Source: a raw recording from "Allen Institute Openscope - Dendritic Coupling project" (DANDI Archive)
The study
Awake head-fixed mice, free to run on a wheel, watch Gabor-patch sequences and natural movies whose patterns are violated in later sessions. A dual-beam two-photon mesoscope records two depths of visual cortex at once, to ask whether coupling between apical dendrites and cell bodies depends on how well visual input matches predictions.

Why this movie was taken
It is one recording of many, with regular Gabor sequences and no violations; it was not chosen for what it shows and may be uneventful. Female mouse 698808 (Rbp4-Cre;Camk2a-tTA;Ai93, 86 days old), primary visual cortex. GCaMP6f in layer 5 pyramidal neurons brightens as calcium rises with activity. Left: nominal depth 15 µm, aimed at apical dendrites. Right: 350 µm, aimed at cell bodies. A bright cell can ghost at the same spot in the other panel. Blank screen 0 to 9.9 s; then to 50.1 s four 0.3 s Gabor images and a 0.3 s blank, every 1.5 s. Running speed is listed as 0 throughout. Recorded at 9.5 Hz, 3 raw frames averaged per frame (about 0.3 s), so single images are barely resolved. Motion-corrected and denoised by the authors; each panel has its own fixed contrast, so brightness cannot be compared between them. Scale not recorded.

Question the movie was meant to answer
What activity, if any, appears in each plane during the blank screen and the Gabor sequences, and is it related between planes?

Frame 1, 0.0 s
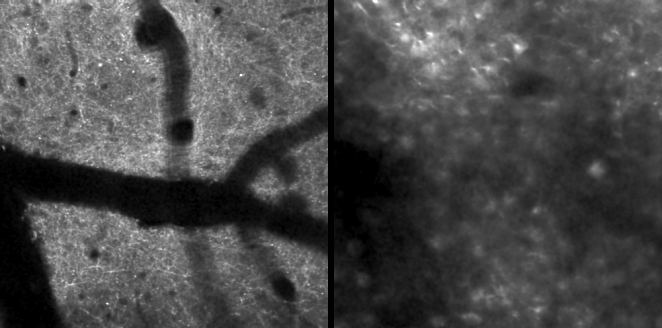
Layer 5 pyramidal neurons span the cortical depth. Their cell bodies lie deep, and each sends an apical dendrite up to branch as a tuft beneath the pia. Sensory drive arrives largely on the basal and perisomatic dendrites, while feedback and other long-range axons target the tuft. In other work, back-propagating spikes and dendritic calcium spikes couple the two compartments, and this experiment asks whether that coupling depends on visual predictability. GCaMP6f reports calcium entering during such events.

In the superficial plane, labelled processes, presumably mostly tuft branches, form a dense mesh with a few brighter threads and puncta. Blood carries no indicator, so the pial vessels stand out as dark trunks and branches. The deep plane is hazier, with short bright processes in one corner and one compact, soma-sized bright spot, probably a layer 5 cell body; few other somata are distinct. Its darkest region probably lies in the shadow of large vessels, which absorb and scatter light, so darkness there need not mean silent neurons.

The mouse is stationary before a blank screen, so any activity now would be spontaneous. One frame cannot separate a calcium transient from strong resting expression, so the bright spot is only a candidate active cell.

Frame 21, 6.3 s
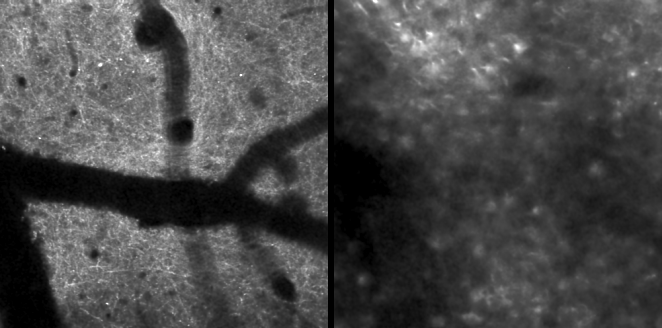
Individual layer 5 neurons fire spontaneously and at different times, although the screen is blank and the mouse still. The deep cell body marked earlier as a candidate fades from 0.0 s and stays dim, so that frame probably caught the tail of a calcium transient. At 0.9 to 1.3 s two other deep spots brighten modestly and then fade; one has a dim centre, as expected of a soma whose nucleus excludes GCaMP6f.

The largest event comes at 1.9 to 2.2 s, when a soma inside the dark region flares, its pointed outline suggesting the bases of dendrites. It has lost more than half its signal by 3.2 s and is near baseline by about 5 s. That fast rise and slower fall fits a spike burst, with the decay set by calcium clearance and the indicator. It also shows that the shadowed tissue holds active cells. A second strong flare follows at 3.8 s, in a cell cut by the field edge, and a ring-shaped cell near the far edge lights for a single frame at 5.7 s.

The tuft mesh shows no matching broad change, only scattered flickering puncta. Since no flaring cell's tuft can be identified, and a pial vessel overlies the 2.2 s cell, this does not show that their dendrites stayed silent.

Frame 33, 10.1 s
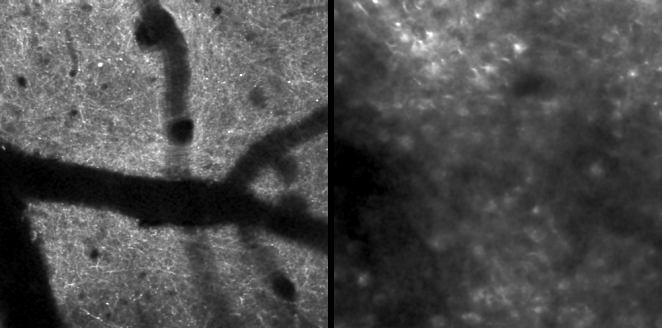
Layer 5 tuft processes now show brief, local calcium events while the deep cell bodies stay comparatively quiet. At 8.2 s a short, curved superficial process below the large vessel lights up far above the surrounding flicker; it is barely evident at 7.9 s and is gone by 8.8 s. A second thread near the lower edge then brightens from 8.8 s, peaks at 9.5 s and is weaker by 10.1 s. A third short branch, at the far end of the tissue above the vessel, rises at 9.5 s, peaks at 9.8 s and fades. It was already rising before the Gabors began at 9.9 s, so it did not need them.

Calcium probably entered single dendritic branches, through a local dendritic spike or a back-propagating burst. The lit length cannot decide between these, because one optical plane cuts only part of a branch, and an axon is also possible. In sparsely labelled mouse V1 layer 5 neurons, events confined to one tuft branch were rare, about 3% of transients (PMC6974354), so the rest of each tuft probably lies outside this plane. No deep soma flares at the matching positions, which argues against ghosts.

Deep sites change only weakly, most clearly a row of beads near the lower edge at 8.2 s. Both planes also drift brighter by a few percent before 9.9 s, but so do the vessels, so that drift is probably not neural.

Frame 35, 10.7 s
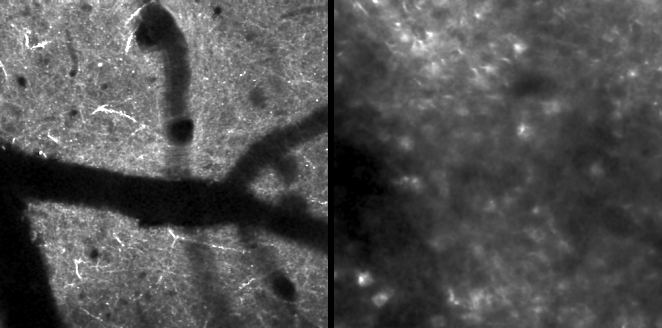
Layer 5 neurons now become active together in both planes, the first clearly shared event in this movie. At 10.4 s one deep soma near the shadowed edge flares, a compact spot higher up starts to brighten, and several tuft segments below the large vessel light, including a hooked branch and a long oblique one. By 10.7 s more than ten segments are lit on both sides of that vessel, some bent or forked as dendrites are. A neighbouring deep soma, a beaded cluster and a short, hooked deep process have joined in.

The diffuse signal between these sites rises too: by about a tenth in the deep plane and about 4% in the tuft mesh, while the vessels stay flat. Much unresolved neuropil, or out-of-focus cells, therefore took part in the deep plane, whereas in the tuft selected branches stand far above the mesh. The lit sites do not overlie one another, which argues against ghosts. Back-propagating bursts reaching the tuft would explain the coincidence, but so would shared input driving separate neurons, and no branch can be traced to a soma.

The burst falls within the first Gabor sequence, 0.5 to 0.8 s after onset, and the diffuse signal climbs from the first images. It is therefore probably at least partly visually driven, but one coincidence cannot exclude spontaneous or arousal-related synchrony.

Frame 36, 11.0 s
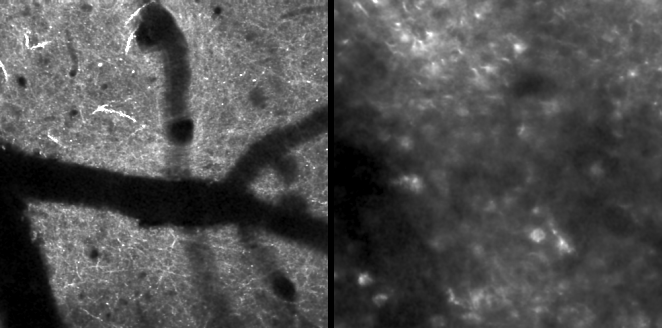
Layer 5 activity passes to a different set of neurons rather than simply spreading. In the deep plane, a round cell body barely visible at 10.7 s becomes one of the brightest, and beside it a beaded, tapering process lights up, either a dendrite or a soma with the base of its dendrite. The beaded cluster also brightens and now includes a soma-sized body. Meanwhile the compact spot higher up and the lower of the two corner somata dim.

The tuft splits too. Branches below the large vessel drop almost to mesh level, while those above it, including the bent, forked one, stay bright. Thin branches can clear calcium within a few hundred milliseconds, so the persistent ones probably received larger or continuing input.

The new somata rise without new tuft segments, so the planes are only loosely matched here. The fourth Gabor is on screen, so different cells may prefer different images, but staggered spontaneous firing would look the same until the sequence repeats.

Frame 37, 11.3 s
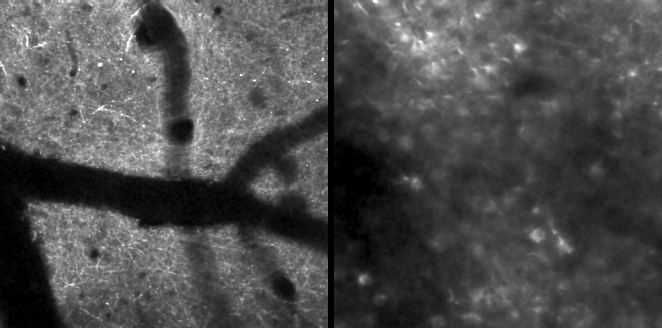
Calcium entry has largely ended in both compartments, and layer 5 processes and somata now recover together, the tuft somewhat faster. The tuft branches above the large vessel, including the forked one, lose more than half their signal within one frame and are left as thin threads just above the mesh. Their input therefore outlasted that to the branches below the vessel only briefly.

In the deep plane, the round soma, its beaded, tapering neighbour and the beaded cluster each lose about a third and remain distinct. The short process near the lower edge almost disappears. Thin branches, with much membrane around little cytoplasm, generally clear calcium faster than somata, and in V1 layer 5 cells GCaMP transients are slower in the soma than in the dendrites (PMC6974354). Later firing in the somata could also contribute.

No new soma or branch clearly lights up, and the diffuse deep signal, still about 8% up at 11.0 s, falls to about 2%. The screen has just gone blank, so this may reflect loss of visual drive, but a spontaneous burst would decay the same way. Lingering somatic signal need not mean continued firing.

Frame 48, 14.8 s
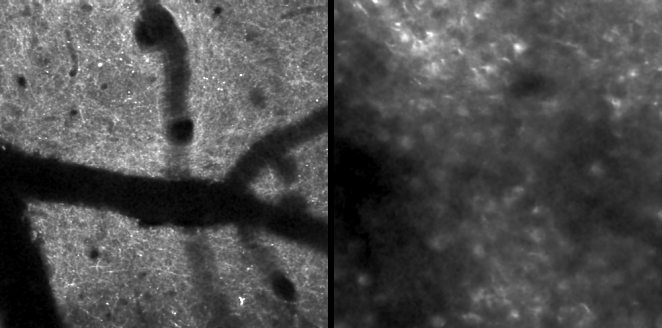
Layer 5 neurons return to sparse, individual firing, and the first sequence's broad burst does not recur during the next two. By 12.0 s the beaded process and cluster have nearly cleared and the round soma has dimmed. At 12.3 s two somata near the deep plane's lower edge flare, and at 12.6 s the round soma follows, brighter at its rim than its centre, as expected when the nucleus excludes GCaMP6f. The tuft mesh shows no matching event, and these flares have mostly faded by 13.2 s.

The round soma's two peaks fall 1.1 to 1.2 s after sequence onset, which hints at a late-image response, but it shows no clear rise at the same phase of the third sequence. The earlier burst may have been an onset response that adapted, or spontaneous synchrony.

At 14.2 s another lower-edge soma flares, alongside a forked superficial branch and a straight row of beads, possibly axonal varicosities. These do not overlie one another. By 14.8 s a compact tuft segment is lit while a deep cell near the far edge brightens moderately and the diffuse deep signal swells again, about 0.4 s into the fourth sequence. The two sites lie far apart, so coupling between the planes remains unproven.

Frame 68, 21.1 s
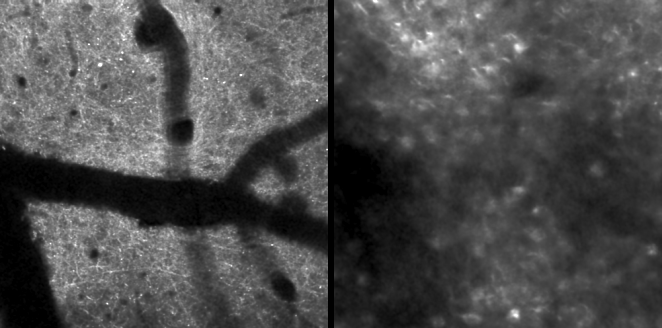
Layer 5 neurons fire sparsely, then one recognisable set of tuft branches repeats its activity together with the same deep process. The compact tuft segment lit at 14.8 s is dark by 15.4 s. Single deep cells flare at 15.1 and 16.4 s beneath a mostly quiet tuft, and at 18.9 to 19.2 s a soma beside the shadow flares; it is near its resting level at 20.2 s.

At 19.9 s the hooked branch and the long oblique branch below the large vessel light again, with small segments above it. Almost all of these were lit in the first burst at 10.4 to 10.7 s, far beyond chance overlap. The short, hooked deep process near the lower edge, which lit then too, lights with them. It lies away from these branches, so neither is the other's ghost. They may belong to one neuron whose tuft and deep process share a spike burst, though no trunk is visible between them.

A ring-shaped soma, probably the round cell of 11.0 and 12.6 s, peaks at 20.2 s with an oblique spot above it; its tapering neighbour stays silent. By 21.1 s most of this has cleared, while a lower-edge soma brightens further. The ring's peak, about 1.3 s after onset, roughly matches its earlier timing, but at 17.0 s it barely rose, so any late-image response is unreliable.

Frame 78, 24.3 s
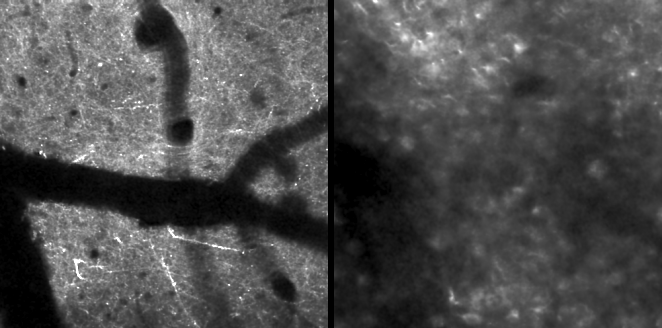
Layer 5 tufts now produce a widespread calcium event in two steps, each matched by a small deep site. First the deep cells fire separately: the lower-edge soma peaks at 21.8 s and has faded by 22.7 s, and a soma at the edge of the shadow brightens at 22.7 to 23.0 s. At 23.6 to 24.0 s the oblique deep spot under the large vessel flares while one set of branches above the vessel lights, including a long curved one beside the descending vessel.

By 24.3 s a different set is strongly lit, mostly below the vessel: the hooked branch, the long oblique one and a further slanting branch, with fainter segments above. The hooked and oblique branches are those of 10.7 and 19.9 s, and the same hooked deep process lights with them for the third time. It has lit on no other occasion so far, and no bright tuft segment lies over it. Such repeated pairing makes a single neuron, carrying one burst to both depths, more likely than chance or a ghost, although no trunk is seen.

The mesh between the branches stays close to its usual level, so selected dendrites admitted calcium, by back-propagating bursts or dendritic calcium spikes. This set's three events come about 0.8 to 1.0 s after sequence onset, which hints at a preferred later image, but most sequences failed to evoke it.

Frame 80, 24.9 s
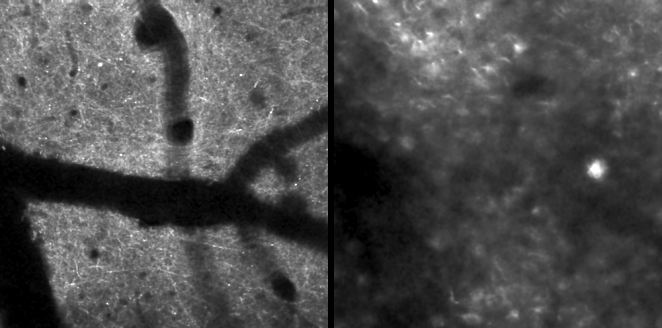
A deep layer 5 soma now fires strongly just as a further set of tuft branches takes up calcium. At 24.6 s this soma, only a faint ring at 24.3 s, flares within one frame. Several tuft segments above the large vessel light with it, some forked, in the region broadly over the soma. The segments below the vessel, with their hooked deep process, are still bright but beginning to weaken. By 24.9 s nearly all these branches are close to mesh level and the hooked deep process has faded, yet the soma stays bright.

The new branches may belong to this soma, lit by a back-propagating burst or a shared dendritic spike, but no trunk connects them, and 0.3 s frames cannot show which compartment led. No lit branch lies directly over the soma, so it is not a ghost. The staggered onsets at 24.0, 24.3 and 24.6 s suggest at least three neurons or branch groups. Slower somatic clearance, or continued firing, could explain the mismatch in decay. The flare falls near the fourth Gabor's offset, so a visual origin remains possible but unproven.

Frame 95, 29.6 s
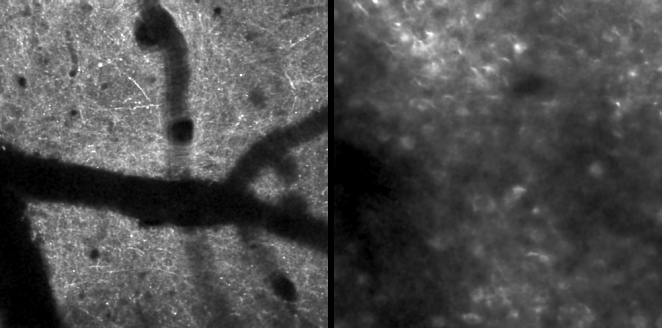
Layer 5 activity falls back to single, staggered events, then a new group of tuft branches takes up calcium from 29.3 s. The soma that fired at 24.6 s loses about three quarters of its signal by 25.8 s, then fades slowly over seconds with no second flare, so its calcium is probably just clearing. Beneath a quiet tuft, deep cells at the field's edges and in the bright half flare one after another at 26.2, 27.4 and 27.7 s.

The short, curved tuft process below the large vessel that lit alone at 8.2 s lights again at 27.1 s, is dark at 28.1 s and is weakly lit at 28.7 to 29.0 s, so this branch can be recruited repeatedly. At 28.7 s a deep process with a swollen, possibly somatic end flares strongly, not beneath it, and is mostly faded by 29.6 s.

By then two converging, beaded branches beside the descending vessel, and others further off, are lit. One of them is the row of beads active at 14.2 and 19.5 s. The oblique deep spot brightens with them. Shared input or dendritic spikes could explain this loose pairing, but no trunk links them. The rise begins at about sequence onset, earlier than the previous bursts, which weakens the case for fixed Gabor locking.

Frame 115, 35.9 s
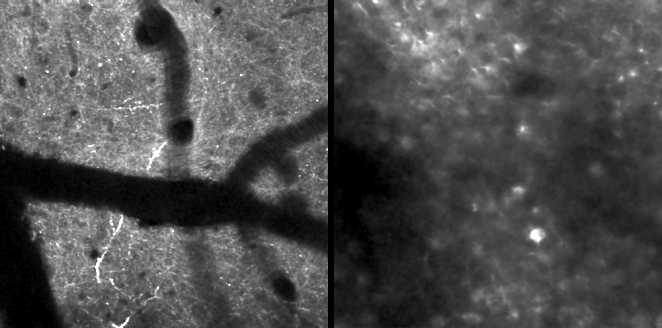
Layer 5 tufts go through one of their widest events at 29.9 s, then stay mostly quiet until a strong shared burst at 35.9 s. At 29.9 s long branches light across the tissue above the large vessel, with others below it. A deep cell near the far edge flares; one lit branch crosses close to it, so some bleed-through is possible. At 30.3 to 30.6 s the set shifts to other branches, and a soma in the bright corner flares. The tuft has largely cleared by 30.9 s.

Deep cells then act singly. At 32.2 s the round soma fires strongly while the tuft adds only its faint row of beads. A soma beside the shadow lights at 33.4 s, the oblique spot weakly at 33.7 s, and the swollen-ended process again at 34.7 s beneath a quiet tuft.

By 35.9 s the round soma flares again, joined by a compact spot and the oblique spot, and long tuft branches are intensely lit. Two, on opposite sides of the large vessel, line up and may be one dendrite passing beneath it. Back-propagating bursts or a dendritic spike could produce this, but no trunk links tuft to soma, and part of the lower branch lit at 14.2 s without this soma. The phase, about 0.5 s after onset, resembles the first burst's start, yet the tuft was quiet near that phase at 32.8 s.

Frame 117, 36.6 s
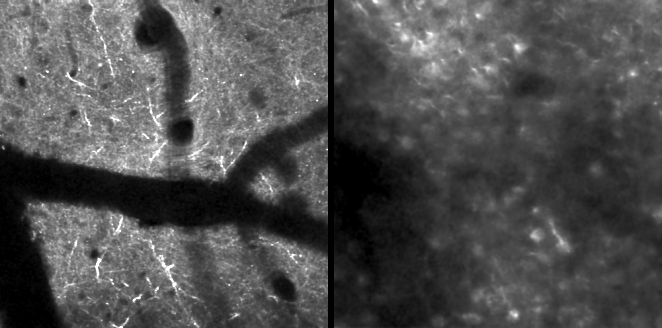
Layer 5 tufts now go through a second, wider calcium event as the first one clears. At 36.3 s the branches lit at 35.9 s are still bright and more have joined below the vessel. The round soma has dimmed only slightly, while its compact and oblique companions fade faster. By 36.6 s that soma has lost over half its signal, yet many new tuft segments light up on both sides of the large vessel, including long beaded and forked ones, the most widespread recruitment so far.

Deep in the tissue, the tapering process beside the round soma, which flared with it at 11.0 s, lights again, and a lower-edge soma brightens. The tapering process is not the swollen-ended one of 28.7 and 34.7 s, which lies lower and stays dark. So different cells accompany each wave. Scattered branches amid a mesh only a few percent brighter suggest that several neurons received shared input, or that one large tuft fired a dendritic spike. The branches lit beside the tapering process's first flare at 11.0 s are mostly not those lit now, so neither set can be assigned to it. The second wave comes near the fourth Gabor's offset, as at 24.6 s, but many other sequences lacked one.

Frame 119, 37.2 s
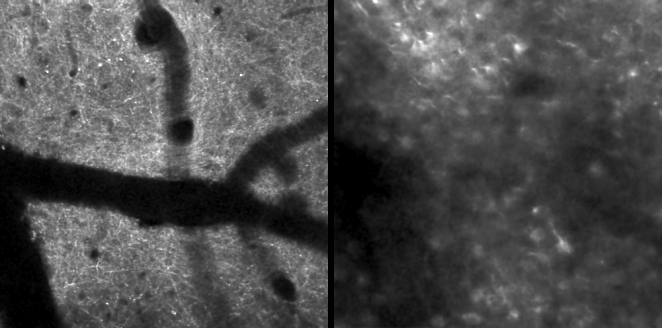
Layer 5 tufts clear the widest calcium event within about 0.6 s, while one deep cell is still peaking. By 36.9 s the branches below the large vessel have lost about two thirds of their signal, including the long beaded one, where a compact spot at a branching site stays brightest. Branches above the vessel fall more slowly: a long one running alongside the descending vessel and the V-shaped one beside the vessel fork are still bright. By 37.2 s all are almost at mesh level, with thin threads radiating from the former spot. The slower upper branches probably belong to a group recruited slightly later. Branch points may also clear more slowly because they hold more cytoplasm per unit of membrane, though larger calcium entry there would look similar.

In the deep plane, the tapering process beside the round soma nearly doubles by 36.9 s, brightest at its wide end, then dims but remains visible. Spikes cross a cell in milliseconds, so this lag probably reflects slower somatic calcium and indicator kinetics, or later firing, and does not show that the tuft led. The lower-edge soma and the round soma fade. The next sequence begins at about 36.9 s, yet its first image recruits no clear new tuft group.

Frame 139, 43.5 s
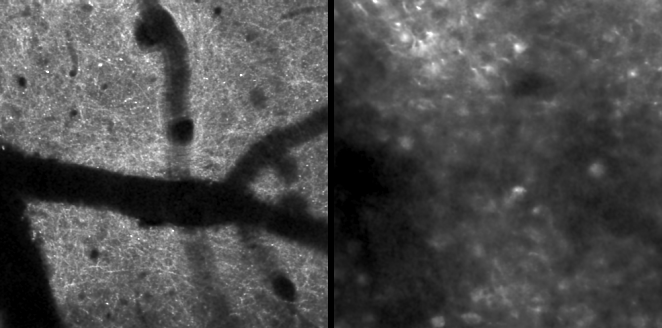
A cluster of layer 5 cells in the deep plane's bright corner fires together at 37.5 to 37.8 s, while the tuft stays almost dark. A pear-shaped soma with a tapering neurite is the strongest. A pointed neighbour and other nearby cells join, and by 37.8 s three or more further cells and a short process toward the far edge are lit. This is one of the largest deep events of the movie so far, yet only a few tuft spots light. It comes 0.6 to 0.9 s into a sequence, so a local visual response is possible, as is shared local input. Most have faded by 38.5 s.

Somata then fire one at a time. A lower-edge soma peaks at 38.1 s and the oblique spot at 38.8 and 39.4 s, brightest at one end. A different lower-edge soma flares twice, at 41.3 and 42.2 s. The soma that fired at 24.6 s flares again at 42.2 s, nearly as strongly, but the branches that lit with it then stay dark. The oblique spot fires again at 43.2 to 43.5 s.

Strong somatic firing can therefore occur without a visible tuft event. In sparsely labelled V1 layer 5 neurons about 40% of somatic transients failed to reach the distal tuft, probably those from low-frequency spikes (PMC6974354). Tufts lying outside the superficial plane would look the same.

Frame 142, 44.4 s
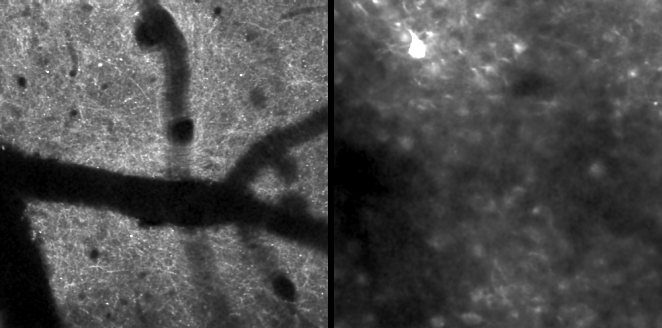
One layer 5 neuron in the deep plane's bright corner fires hard enough to produce one of the strongest somatic calcium events so far, while the tuft stays near its usual level. Faint at 43.5 s, its body and a tapering neurite begin to brighten at 43.8 s, and by 44.1 s both are intense and remain so at 44.4 s, with thin basal processes also visible. The pear shape fits a pyramidal cell with a proximal dendrite lying partly in the plane, perhaps the tilted base of its apical dendrite. By place and shape it is the cell that led the corner cluster at 37.5 s, now firing almost alone: its round neighbour barely changes. The rise probably reflects a spike burst, but clipping hides whether calcium is still climbing.

Strong somatic firing therefore need not bring a visible tuft event, as at 37.8 s. Back-propagation may have failed, or the cell's tuft may lie outside the superficial plane.

Meanwhile the oblique spot clears and the soma that flared at 42.2 s keeps fading. The burst starts about 0.9 s after sequence onset, near the fourth Gabor. The cell's earlier flare came slightly earlier in its sequence, but two events among many sequences cannot establish a visual response.

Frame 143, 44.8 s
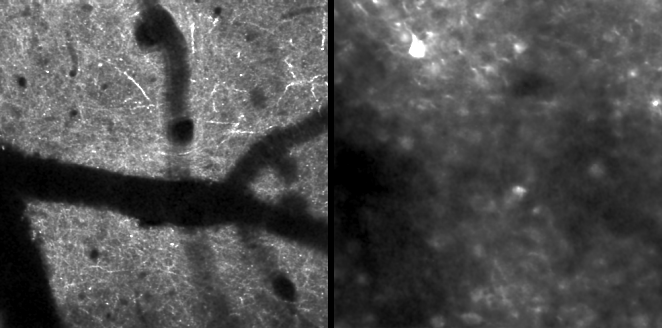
Layer 5 tuft branches take up calcium within a single frame, as two deep sites brighten with them. By 44.8 s segments light across the tissue above the large vessel: a straight beaded one, another beside the descending vessel, and forked ones toward the far edge. The straight branch also lit at 29.6 to 29.9 s, so it belongs to a group that can be recruited repeatedly. The mesh rises only a few percent, and most of the tuft below the large vessel shows only weak flecks, so a limited number of neurons' branches were probably recruited.

In the deep plane the oblique spot flares with a fainter tail, as it did at 29.6 s. It lies under the large vessel, not a lit branch, so it is unlikely to be a ghost. A compact spot near the far edge also brightens, but it lies close to forked tuft segments, so some bleed-through is possible.

The corner cell stays bright, but it fired about 0.9 s earlier. Back-propagation takes milliseconds, so its first burst did not cause this event, though continued firing could contribute. The event comes about 0.4 s after sequence onset, near the phase of some earlier bursts.

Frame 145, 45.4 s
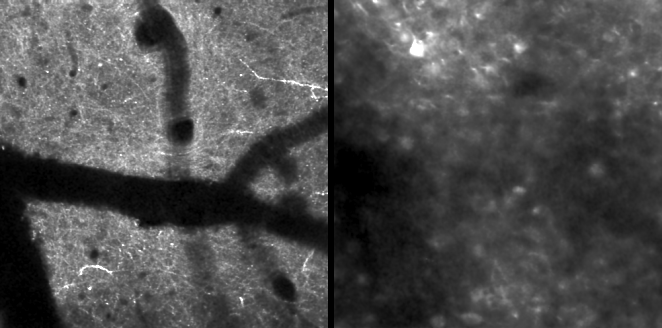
Layer 5 tufts pass calcium entry from one set of branches to another, and a third set seen before takes part. By 45.1 s the straight beaded segment and the branch beside the descending vessel have each lost a third or more of their signal. Meanwhile the long curved branch and its companions above the large vessel reach their peak. These are almost exactly the branches of 24.0 s, and the oblique deep spot, which flared with them then, is again at its peak. That spot also fired several times without these branches, so the pairing may be one neuron whose bursts only sometimes reach the tuft, or chance.

By 45.4 s a new branch is bright along a long stretch to a fork near the far edge, a curved process below the vessel that began at 45.1 s is stronger, and a segment near the far edge below the vessel has joined. This handover probably reflects separate neurons or branch groups, each recruited by a dendritic spike or back-propagating burst. No new deep soma flares with the last set, so its parent cells may lie outside the plane.

The deep compact spot has nearly gone by 45.4 s while the nearby tuft fork stays lit, which weakens the bleed-through explanation. The oblique spot also fades by then. The corner cell shrinks back toward its body as its neurite clears.

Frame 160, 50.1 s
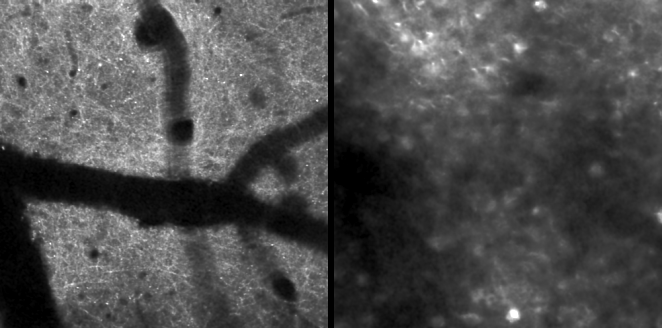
Layer 5 tufts fall silent after the two-stage event, while single deep neurons keep firing beneath them. By 46.0 s nearly every lit tuft branch is back at mesh level, and the tuft shows no new event through 50.1 s. The deep corner soma is still at half its peak at 46.0 s and nears its resting level only around 48 s, so its calcium clears over seconds, or some firing continued.

A short deep process with a swollen end, active before at 27.4 and 37.8 s, flares at 47.0 s and has mostly faded by 47.9 s. A cell cut by one field edge flares at 47.3 s, and another, also active at 27.7 s, flares at 48.5 and again at 49.8 s. At 50.1 s a lower-edge soma fires strongly, with a weaker cell at the opposite edge, and no tuft segment lights over either.

Across this recording, both planes show sparse activity with occasional near-coincident bursts, and many deep events lack a visible tuft partner. One set of tuft branches, however, lit three times (10.7, 19.9 and 24.3 s), each time with the same hooked deep process, which lit at no other time, so same-cell coupling is likely there. Individual events stay loosely timed, but the diffuse deep signal tends to rise slightly in mid-sequence and dip in the blank gap, a weak sign of visual drive.

